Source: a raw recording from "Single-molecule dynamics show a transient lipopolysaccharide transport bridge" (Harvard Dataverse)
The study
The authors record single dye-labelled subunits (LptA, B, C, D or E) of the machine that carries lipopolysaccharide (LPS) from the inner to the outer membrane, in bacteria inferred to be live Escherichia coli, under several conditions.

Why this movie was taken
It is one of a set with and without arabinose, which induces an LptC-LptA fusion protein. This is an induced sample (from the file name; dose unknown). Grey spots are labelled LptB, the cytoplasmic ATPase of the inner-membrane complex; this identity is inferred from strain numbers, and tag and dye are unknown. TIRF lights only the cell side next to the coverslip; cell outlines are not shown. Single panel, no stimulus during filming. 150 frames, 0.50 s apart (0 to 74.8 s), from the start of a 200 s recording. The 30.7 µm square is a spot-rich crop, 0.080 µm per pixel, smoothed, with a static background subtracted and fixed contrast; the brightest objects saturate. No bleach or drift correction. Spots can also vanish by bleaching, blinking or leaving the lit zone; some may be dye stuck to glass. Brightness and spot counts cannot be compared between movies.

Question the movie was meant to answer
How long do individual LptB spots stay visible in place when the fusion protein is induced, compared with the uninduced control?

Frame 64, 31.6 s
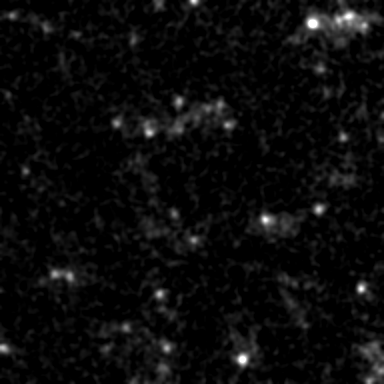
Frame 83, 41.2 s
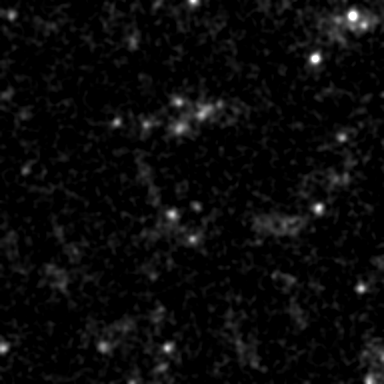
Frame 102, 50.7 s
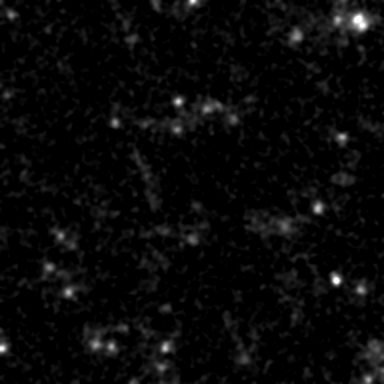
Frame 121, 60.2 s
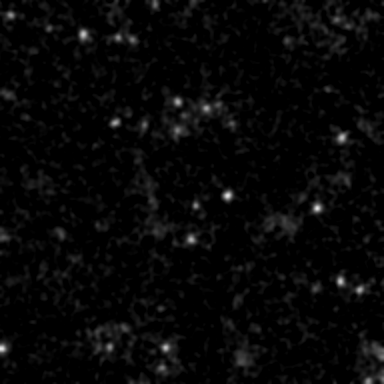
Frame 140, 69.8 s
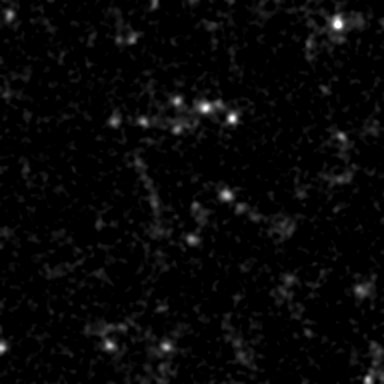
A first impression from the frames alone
A bright LptB spot creeps slowly in one direction instead of being either fixed or freely roaming. The frames show the spot faint at 44.7 s and saturated at 46.7 s. From then to 60.2 s it shifts stepwise toward its fixed neighbour, by roughly 0.6 µm (about 1 µm if the 44.7 s position counts). The neighbour, about 2 µm away, barely moves, and long-held spots elsewhere drift only slightly, the opposite way along the main axis of this shift, so stage drift does not explain it. Earlier occupants of this area (2 to 17.6 s and 25.6 s) lie along roughly the same 1.4 µm stretch. The notes treat LptB as held or mobile, and describe this object as settling at a site. A slow creep suggests a third state: a cluster dragging several inner-membrane complexes, a bridge attached to an outer-membrane translocon that itself creeps, or a complex corralled along part of the envelope. This mechanism is inference. It matters for dwell times, because a tracker with a small search radius would cut such a stay short.

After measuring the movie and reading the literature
Wandering bright spot lies outside any visible cell
One bright spot, read as a slowly creeping piece of the LPS-transport machine, does not creep steadily: it wanders with jumps and pauses, reverses on other visits, and lies beyond the end of any visible bacterium, so it may well be a stray fluorescent particle, though its identity could not be tested.

The first reader proposed a third state for LptB, a slow one-way creep, from one spot. What could not be tested comes first: no cell outlines exist, no LptD or LptE movies were offered, and the paper could not be opened (only the record was read).

The displacement is real. In frames 88-123 this one spot moves about 1.2 µm. Drift in those frames is about 1 px and opposite in x, and the six steadiest of 12 reference spots hold 28-48 nm after correction.

It is not a steady creep. The spot vanishes at frame 93, reappears 0.75 µm away, relaxes over 4 s, shifts near frame 105 and pauses until 119. None of 300 simulated creeps per window looked so uneven. I cannot call it true hopping between fixed sites, because simulated random walks usually favour steps too (91-95%), and for 94-123 most equal the observed value (60%). One measurement favours the reader: the net shift in 94-123 exceeds a random walk in all but 3% of simulations, 2% for 94-119, though 10% for 88-123. Occupants of the same place at other times also move backward (frames 21-23 and 52-56).

The spot lies where no cell is visible. Averaging shows cells as rods; the nearest pole is about 1 µm away. With the spot absent its path reads 3.5-4.9 counts, against 2.7-4.0 in chosen empty patches and 16-32 in rods. Against this, the path is 1-2 counts above the darkest parts of the field, and zero-clipping with background subtraction could hide a very dim body. Spots off visible bodies are ordinary here: 72 of 252 testable tracks over all six movies, in both conditions. This spot is brighter than 99% of detections at the time, but bright tracks are not enriched off-body overall (9 of 41 against 63 of 211).

The best reading is a stray fluorescent particle near the glass (inference, about 60%); LptB in a dark or tilted cell is the main rival (25%). A brightening of the neighbour while the spot is missing hints at a fast excursion, but it is one event and a similar bump occurs without a disappearance.

No clear copy appears in five other movies. The nearest paper opened shows TonB and FepA confined on cells; nothing here adds to it. The modest lesson is that dwell-time analysis should exclude spots off cell bodies. Whether the authors did so is unknown.

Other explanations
(1) Labelled LptB, or a cluster, in a dark, tilted or dead cell with almost no diffuse signal, diffusing slowly and pausing: about 25%. For: path 1-2 counts above the darkest floor; reuse of one stretch; a motion a random walk can give. Against: any body is under about 10% of nearby rods.
(2) Several molecules or particles binding and blinking at neighbouring off-body sites: about 12%. For: frame-93 gap; elongated double spots in frames 30-36. Against: intermediate positions in 94-102.
(3) Steady directional creep of a cluster or an outer-membrane-anchored bridge: about 3%. For: net shift beyond Brownian at 2-3% in two of three windows. Against: 0 of 300 creep simulations per window match; plateau; backward moves on other visits; off-body place.
(4) Drift or repeated frames: excluded.

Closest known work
PMC5147803 (opened, passages), the nearest: single-molecule tracking of TonB and FepA in live E. coli, each confined to a region of about 0.27 and 0.18 µm radius. Same: envelope proteins that are neither fixed nor freely roaming. Differs: other proteins, on cells, millisecond-to-second scale. Left as new: nothing established; only one wandering off-body spot of unknown identity.
PMC6536506 (opened, passages): HaloTag-dye labelling in E. coli needs repeated washes to remove unbound dye. Relevant only if a similar dye was used here (unknown); the passages read do not describe wandering off-cell spots.
PMC11912417 (not opened; search entry only): immobile LPS and outer-membrane proteins in growing E. coli; a lead against a creeping outer-membrane anchor.

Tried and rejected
The claim that the spot truly hops between fixed sites was withdrawn: the same step fit prefers steps in over 90% of simulated random walks. The claim that brightness marks off-body objects was withdrawn: 9 of 41 bright against 63 of 211 dimmer tracks are off-body. The automated body level in a check put the target 'on body' (13.9) because light from the spot's own undetected frames leaked in; measured in clean frames it is 3.2-3.6. Fixed-coordinate reference fitting failed with a script error and was replaced. The neighbour's brightening is not accepted as proof of an excursion.
DATA HANDLING: averaging cannot create the spot or its motion, which are in single frames. Zero-clipping (60% of background pixels) and the subtracted smooth background could hide a very dim body, so they could contribute to the off-body reading. The 150-frame crop hides what follows; saturation affects brightness, and its effect on position was reduced by censoring saturated pixels.

